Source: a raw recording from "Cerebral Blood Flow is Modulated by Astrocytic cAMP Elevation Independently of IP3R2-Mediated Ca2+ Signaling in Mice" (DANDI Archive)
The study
The authors ask whether raising cAMP in mouse cortical astrocytes changes blood-vessel diameter, and whether this needs calcium release through IP3R2. Blue light drives cAMP production by bPAC, a bacterial adenylyl cyclase expressed in astrocytes by AAV.

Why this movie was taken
It is one of many recordings, from the control group compared with bPAC mice: a female C57BL/6j, about 10 weeks old, under ketamine-xylazine. A one-photon macroscope views somatosensory cortex from above. Albumin-mScarlet labels plasma, so surface vessels are bright. Left: fluorescence. Right: smoothed change from the first 18 s, from -5% (black) to +5% (white), mid-grey none. Bright lines along both walls mean widening, dark lines narrowing; one of each means movement. A 25 ms blue pulse is expected at about 19 s, but this time comes from the study's other recordings and is not stored here. The clip runs 0 to 119.2 s, 150 frames about 0.8 s apart, each averaging four of 1600 raw frames (231-830 used). Small sideways shifts were corrected and broad brightness changes divided out; background bleaching may still affect slow, even changes across vessels. The scale is not recorded.

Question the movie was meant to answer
Does vessel diameter change around a blue-light pulse in a control mouse, and if so when and where?

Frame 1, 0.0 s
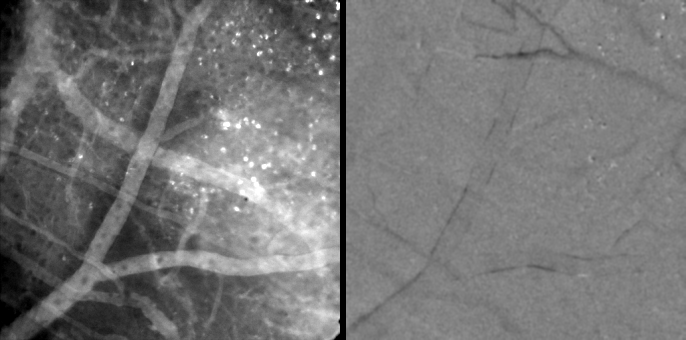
This is the surface circulation of mouse somatosensory cortex, outlined by albumin-mScarlet in the plasma. Pial arteries spread over the brain, send branches down into it, and set flow through their smooth-muscle tone; veins drain it. The long, even-walled vessel with a side branch is probably an artery, since it lies over a broader, blurrier vessel that is probably a vein. The scattered bright spots may be cells that hold the label, but their identity is uncertain.

Astrocyte endfeet wrap vessels within the cortex, though they are unlabelled here. In bPAC mice, blue light makes astrocytes produce cAMP; this control mouse should lack that step, so any change after the pulse would have to come from spontaneous tone, the light itself or other causes. In naive mice, enough blue light alone relaxes arteriolar smooth muscle, from about 0.5 mJ (PMC5290324).

The system is in its pre-stimulus baseline and not perfectly still. The presumed artery is about 1% narrower than its average for the first 18 s, along the trunk and the side branch alike. Faint dark lines follow both walls along its upper course; lower down mainly one wall darkens, so slight displacement probably adds to the narrowing. Small fluctuations in muscle tone could explain this. The strongest dark streak, near the top, branches and follows a thin vessel that crosses the artery, so this vessel probably holds less labelled plasma than usual; it may be meningeal. The presumed vein shows no clear wall change.

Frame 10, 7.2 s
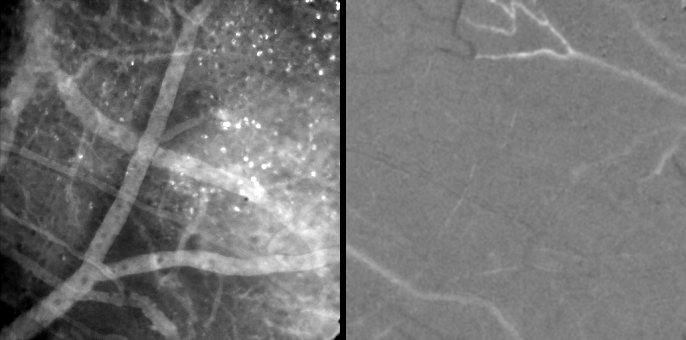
The presumed artery relaxes and then returns close to its starting tone, all before the expected pulse. Both walls of the trunk and its side branch turn from dark to bright by 3.2 s, stay bright at 4.8 s and have almost faded by 7.2 s. The widening peaks near 4.0 s at about 2.5% above its baseline average, in every stretch of trunk and branch together. Spontaneous vasomotion, often near 0.1 Hz in mouse arterioles (PMC12096159), is the likely cause, though one swing does not establish a rhythm.

Thinner vessels behave differently. The branching one near the top and a broader, blurred one crossing the lower artery change along their whole width, reverse sign more than once, and end bright. Their plasma content probably varies as red cells, which exclude the label, pass unevenly, though unresolved widening is possible. The branching vessel may be dural because it seems to cross over the artery. A thin, straight vessel crossing mid-trunk swings faster than the artery: it is narrow near 2.4 s, wide near 4.8 s and narrow again near 7.2 s, by up to about 4%. The presumed vein still shows no paired wall change.

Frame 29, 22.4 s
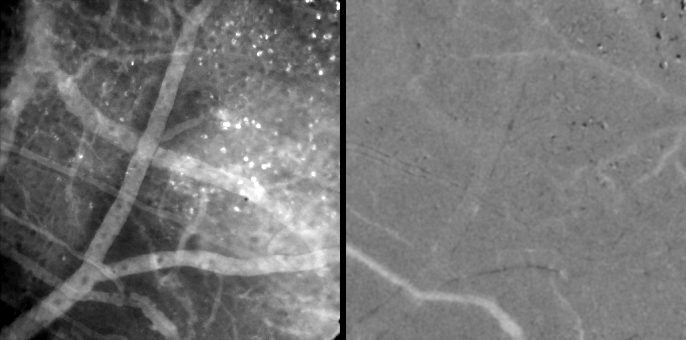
About 3 s after the expected pulse, the presumed artery shows no clear dilation or constriction. It is slightly narrow at 14.4 s, by about 1%, close to its baseline average from 17.6 to 20.8 s, and about 0.6% narrow at 22.4 s, all within its spontaneous range. The side branch darkens on one wall while brightening on the other at 17.6 and 20.0 s, and bright cell-like spots carry paired light-dark edges from 17.6 s, so small movements add to these changes.

The thin, straight vessel crossing mid-trunk has its own, faster rhythm. It narrows near 11.2 and 15.2 s and most strongly, by about 6%, at 21.6 to 22.4 s, when dark lines follow both its edges. The broad, blurred vessel crossing the lower trunk, perhaps a vein, brightens along its whole width close to these moments, at 12.0, 15.2 and 22.4 s. At 21.6 s fine branches near the lower fork brighten one frame before it. Narrowing of a small, probably dural, artery may briefly let fewer red cells in, so that plasma-rich blood passes from fine branches into wider vessels. The last event follows the expected pulse, but the rhythm was already running, so it need not be a light response. Sampling every 0.8 s could also alias breathing or heartbeats.

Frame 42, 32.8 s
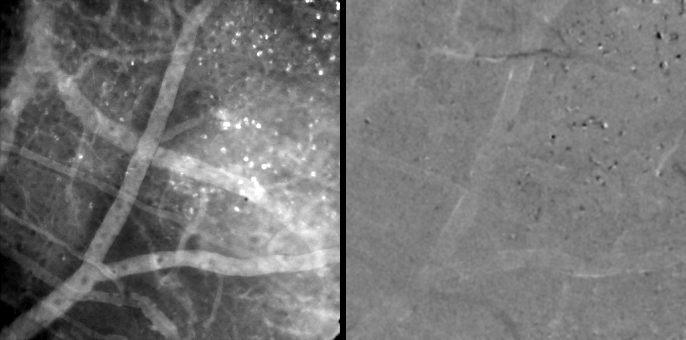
The presumed artery may be relaxing slightly, about 10 to 14 s after the expected pulse. Its lumen brightens mildly, and by 32.8 s both walls of the upper trunk carry faint bright lines. Lower down mainly one wall brightens, as does the far part of the side branch, so movement may contribute there. Nothing here clearly exceeds the swing before the pulse, making spontaneous smooth-muscle tone a sufficient explanation. The even lumen brightening could reflect plasma content or residual background correction rather than diameter.

The thin branching vessels near the top again change most: they brighten together at 27.2 s, darken by 29.6 s and are fading by 32.8 s, while a neighbouring stretch stays bright. Opposite signs along connected segments favour uneven red-cell passage over a shared constriction. The vessel crossing the lower trunk loses its brightening by 24.0 s, and the mid-trunk thin vessel loses its dark edges, so both changes were brief. The presumed vein shows no clear wall change.

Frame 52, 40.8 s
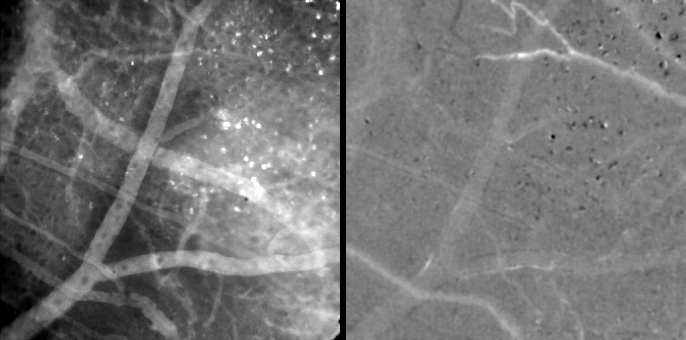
About 20 s after the expected pulse, the presumed artery still shows no clear dilation: its width stays within about 0.5% of its baseline average from 33.6 to 40.8 s. Its trunk keeps the mild, whole-lumen brightening seen earlier. The sharper changes are one-sided: a short bright streak along one wall near the lower fork from 38.4 s, and unequal edges on the side branch. They suggest movement more than relaxing muscle.

Thin vessels show the strongest changes, probably because stretches rich in plasma alternate with stretches packed with red cells. A curled vessel near the presumed vein's brightest part brightens over a short length at 35.2 s, is gone by 36.8 s, and is dark along a longer course at 38.4 s. The vessel crossing the lower trunk brightens at 35.2 s, fades by 36.8 s and returns at 40.8 s, both times as the thin mid-trunk vessel narrows by about 3%. The top network, still partly dark at 39.2 s, is bright across and beyond the artery at 40.8 s, but its curled stretch turns faintly dark. Such fast, whole-width reversals favour changing contents over vasodilation, and their repetition without a new pulse argues against a light response.

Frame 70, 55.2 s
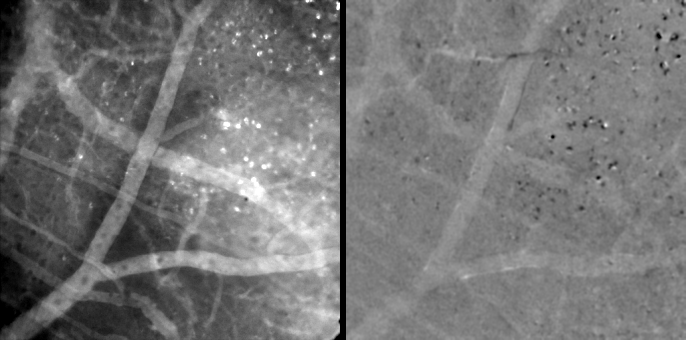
The presumed artery constricts slightly and recovers, about 26 to 31 s after the expected pulse. From 44.8 to 46.4 s it is about 1.5% narrower than its baseline average along trunk and side branch, then about 0.8% wider at 50.4 s and back near average by 55.2 s. The trunk also drifts slowly sideways, so the narrowing shows mainly as a dark line on one upper wall and the rebound mainly as a bright line on the opposite wall. A swing of this size and duration fits spontaneous smooth-muscle tone, like the one before the pulse, and is not a sustained dilation.

The lumens of the trunk, side branch and presumed vein are all mildly brighter, which fits slow background bleaching better than relaxing muscle.

The top network loses its brightness by 43.2 s, brightens at 44.8 and 49.6 to 50.4 s and is partly dark at 55.2 s. The vessel crossing the lower trunk also brightens briefly at 49.6 and 53.6 s, each time as the thin mid-trunk vessel narrows; at 48.8 s fine branches near the lower fork brighten first. Plasma-rich blood probably passes from fine into wider vessels again. A short stretch over the presumed vein's brightest part lights up at 50.4 to 52.8 s, then fades, probably plasma-rich blood passing locally.

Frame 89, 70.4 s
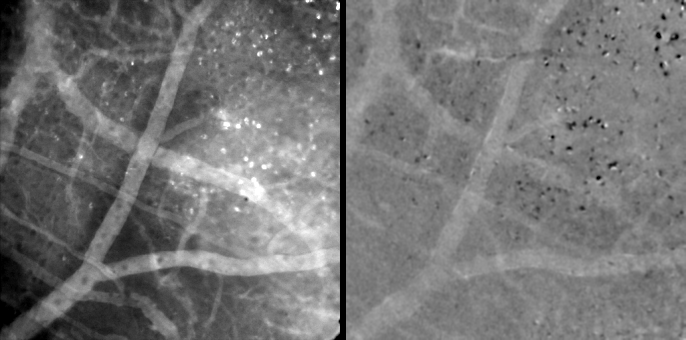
The presumed artery shows only slow, small changes in calibre up to about 51 s after the expected pulse. It is about 1% narrow near 59 s and about 0.6% wide from 66 to 70 s, in trunk and side branch together, which is within its spontaneous range. The dark edge on one upper wall fades by about 60 s, and a short bright streak follows one wall of the lowest trunk from 62.4 to 68.0 s. Slight relaxation on top of sideways drift would make one wall change more than the other. Lumens of the artery and presumed vein stay mildly brighter together, probably because circulation renews plasma label while stationary fluorescence bleaches.

The top vessel goes from dark where it crosses the artery, through neutral, to mostly bright from 60.0 to 69.6 s, then turns dark there within one frame at 70.4 s, just as its curled stretch brightens. The brightening runs unbroken across and beyond the artery, supporting a separate overlying, possibly dural, vessel. During much of this time the thin mid-trunk vessel stays wide and the vessel crossing the lower trunk stays near neutral, so their rhythm pauses. At 68.8 s the mid-trunk vessel narrows again and fine branches at the lower fork brighten with the lower vessel. Uneven red-cell passage remains the likely cause of the brightness changes.

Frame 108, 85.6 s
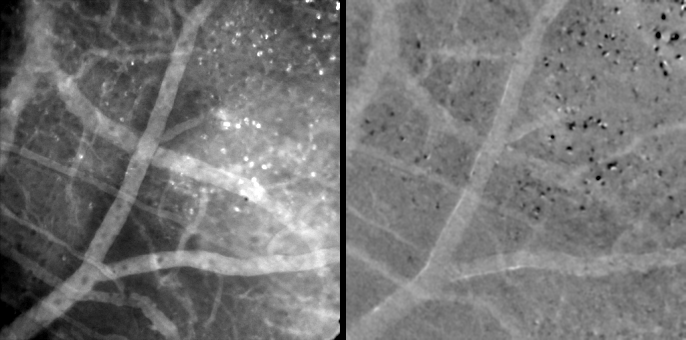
The presumed artery narrows and then relaxes slightly, about 55 to 67 s after the expected pulse. It is about 1% narrower than its baseline average at 74.4 to 75.2 s, when one upper wall darkens, and about 1% wider by 85.6 s, when a bright line follows the opposite wall through much of the trunk and the side branch brightens along its lower edge. Trunk and branch change together, which sideways movement alone would not do; the artery's slow drift probably decides which wall shows the change more. The widening is less than half the one before the pulse, so spontaneous tone is a sufficient explanation.

The top vessel darkens again across the artery at 79.2 to 81.6 s, then turns bright by 85.6 s, when the vessel crossing the lower trunk and a faint vessel beyond the presumed vein also brighten along their widths, probably with plasma-rich blood. The vessel crossing the lower trunk had already brightened at 73.6 to 74.4 s, as the thin mid-trunk vessel narrowed by about 3%. The presumed vein shows no paired wall change.

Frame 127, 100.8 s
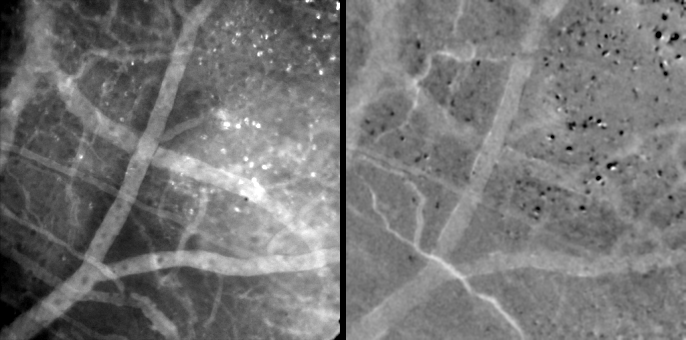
The presumed artery loses its slight relaxation and then widens again, about 69 to 82 s after the expected pulse. It is back at its baseline average by 88.0 s, when one upper wall darkens, and slightly narrow along the upper trunk at 91.2 s. At 98.4 to 99.2 s it widens by about 2%, in trunk and side branch together, with bright lines on one trunk wall and the branch's lower edge; by 100.8 s it is within 1% of average. This nearly equals the widening before the pulse. Its brevity and late onset fit spontaneous vasomotion better than a response to one flash.

The thin vessels show their strongest changes yet. The top network brightens sharply at 92.8 s on both sides of the artery, fades by 96.0 s and partly returns at 98.4 s. By 100.8 s its curled stretch is bright but its crossing is nearly neutral. The thin vessel at the lower fork brightens at 96.0 to 96.8 s, fades, then at 100.8 s shines unbroken over the artery with two connected branches. Both times the thin mid-trunk vessel narrows by more than 4%. Plasma-rich blood probably fills these overlying vessels when less blood enters through that vessel, though unresolved widening could contribute.

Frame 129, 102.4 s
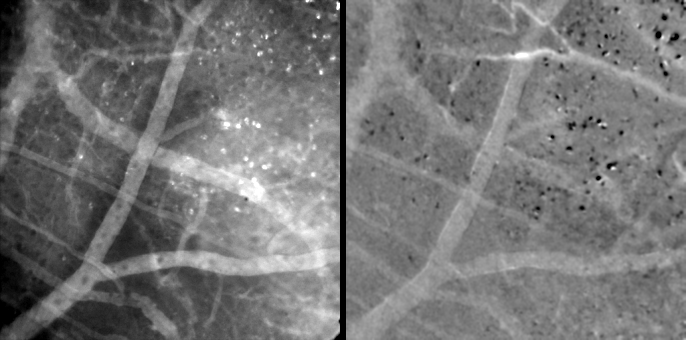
Plasma-rich blood appears to pass through the overlying vessels in order, from fine to wide. At 100.8 s the fine vessels at the lower fork are bright. At 101.6 s they have faded, while the broad vessel crossing the lower trunk and the top vessel's crossing over the artery light up. By 102.4 s the lower vessel is much weaker, and the brightening runs on through the top vessel's broader far stretch and begins in a second branch joining it. The same order, with the same one-frame delay at the lower fork, was seen at 21.6 to 22.4 s and 48.8 to 49.6 s. This supports passing contents over widening of the walls, and thin branches merging into wider vessels would fit venules, possibly dural.

The top vessel's curled stretch fades as the crossing brightens. The two have usually changed in opposite senses, so this looks more like red cells switching between connected paths than one plug moving from one to the other. Flow direction there stays open, and sampling every 0.8 s could mislead about it. The thin mid-trunk vessel is about 5% narrow at 100.8 to 101.6 s and recovers by 102.4 s.

The presumed artery stays within about 0.7% of its baseline width about 83 s after the expected pulse; one bright and one dark upper wall reflect its slow displacement.

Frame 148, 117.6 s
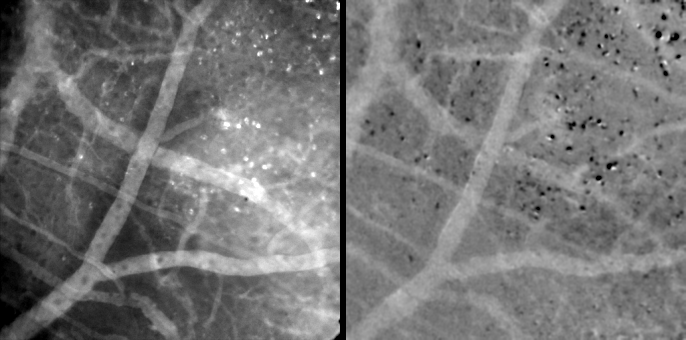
The presumed artery still shows no sustained dilation about 99 s after the expected pulse, but its tone keeps fluctuating. It is about 1.7% wider than its baseline average at 104.8 s, in trunk and side branch together, about 1% narrow at 110.4 s and within 0.5% of average at 117.6 s. The widening shows mainly as a bright line on one trunk wall and the narrowing as a dark line on the opposite upper wall, because the trunk has also drifted slightly sideways. These brief swings fit spontaneous vasomotion. The lumens of the artery, its side branch and the presumed vein are all evenly brighter, as expected if stationary label bleaches while circulation renews plasma label.

The top vessel's brightening weakens by 104.8 s, then returns at 105.6 to 106.4 s as strongly as at any time in the movie, running on into the far stretch, and fades by 107.2 s. The thin mid-trunk vessel narrows by more than 5% at the same time, again linking its calibre to plasma-rich filling. A vessel running toward the presumed vein's brightest part brightens at 104.8 s, fades by 107.2 s and returns at 117.6 s. It may be a tributary with uneven red-cell content; its repeated changes do not suggest a delayed, lasting light response.

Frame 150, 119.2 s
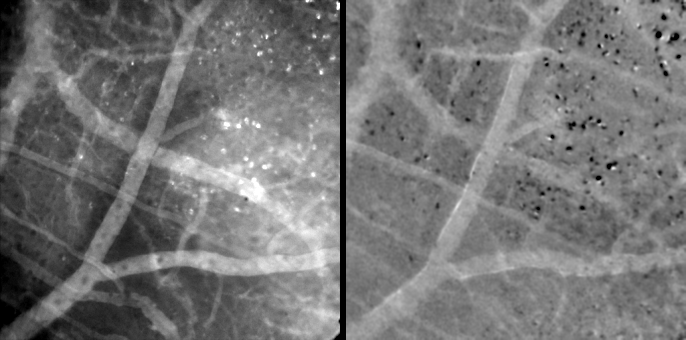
The presumed artery is widening slightly as the recording ends, about 100 s after the expected pulse. A bright line starts faintly along the lower trunk's wall at 118.4 s and by 119.2 s follows that side through much of the trunk, together with the side branch's lower edge near the fork. Width rises from about 0.4% to 1.5% above its baseline average, in trunk and branch together. Similar edges at 85.6, 98.4 and 104.8 s also marked slight widening and then faded, so another spontaneous swing is likelier than a late light response, but the movie stops before showing whether it reverses.

The vessel running toward the presumed vein's brightest part loses its brightening within these 1.6 s, again fitting passing plasma-rich blood. The top network stays bright.

Overall, this control mouse shows no sustained diameter change after the expected pulse. Its presumed artery widens and narrows by about 1 to 2.5% throughout, and its largest widening came before the pulse. Small light effects could be hidden in these swings, and the pulse time is inferred.

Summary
Pial arteries set cortical blood flow through smooth-muscle tone, and veins drain it. Albumin-mScarlet in the plasma outlines both. Astrocytes, unlabelled here, wrap vessels within the cortex, and this control should lack the light-driven cAMP step. The presumed artery swings by about 1 to 2.5% throughout, trunk and side branch together, probably through spontaneous vasomotion. It began about 1% narrow at 0.0 s, widened 2.5% by 4.0 s and nearly recovered by 7.2 s. After the expected pulse at about 19 s it was narrow near 45.6, 59, 75 and 110.4 s and wide near 50.4, 85.6, 99.2 (about 2%), 104.8 and 119.2 s. Slow sideways drift makes many swings look one-sided. Lumens of the artery and presumed vein slowly brightened together, probably because circulation renews plasma label while stationary fluorescence bleaches. Thinner overlying vessels changed most, probably as plasma-rich and red-cell-rich blood alternated. Many of their changes were linked: a thin vessel crossing mid-trunk narrowed about every 4 to 5 s for much of the movie, and fine, then wider, vessels brightened in turn.

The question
This movie answers partly: it shows no clear, sustained diameter change after the expected pulse. From 19 to 40 s the presumed artery stayed within about 0.8% of its baseline average. Its largest widening, near 4.0 s, came before the pulse; the largest afterwards, near 99 s, was brief and began almost 80 s later. The faint widening at 32.8 s did not exceed the earlier swing. The widening at 119.2 s is cut off by the end. The thin mid-trunk vessel narrowed most at 21.6 to 22.4 s, soon after the expected pulse, but its rhythm was already running and nearly equal narrowings recurred at 100.8 to 106.4 s. Slight widening near 98 s also appears in several other recordings of the study, so a shared cause there cannot be excluded. The pulse time is inferred, and one control cannot test cAMP or IP3R2.

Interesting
1. The thin, straight vessel crossing mid-trunk narrows by about 3 to 6% roughly every 4 to 5 s, with a pause near 60 to 67 s. Fine vessels brighten at its clearest narrowings, and the broad vessel crossing the lower trunk about one frame later; the top vessel often follows. It may be a dural arteriole whose constriction lets fewer red cells in. Confidence is high for the linked timing and low for cause, vessel type and flow direction, since 0.8 s sampling could alias breathing or heartbeats. Fast two-photon imaging with labelled red cells, depth sections and heart and breathing records could test this.

2. Small dark spots keep their places along the presumed artery from 0.0 to 119.2 s. Flowing red cells would not stay put, so they could be unlabelled cells over the vessel, perhaps dural, or cells stuck to its wall. Adherent leukocytes would be more typical of venules, but coordinated diameter swings favour an artery, and similar spots lie on large surface vessels in other mice of the study. Confidence is high that they persist and low about their identity. Depth-resolved imaging with leukocyte and smooth-muscle labels would help.

3. Bright cell-like spots, mostly on one side of the artery, may be macrophages that took up albumin. Confidence is low. Macrophage reporter mice or CD206 staining could test this.

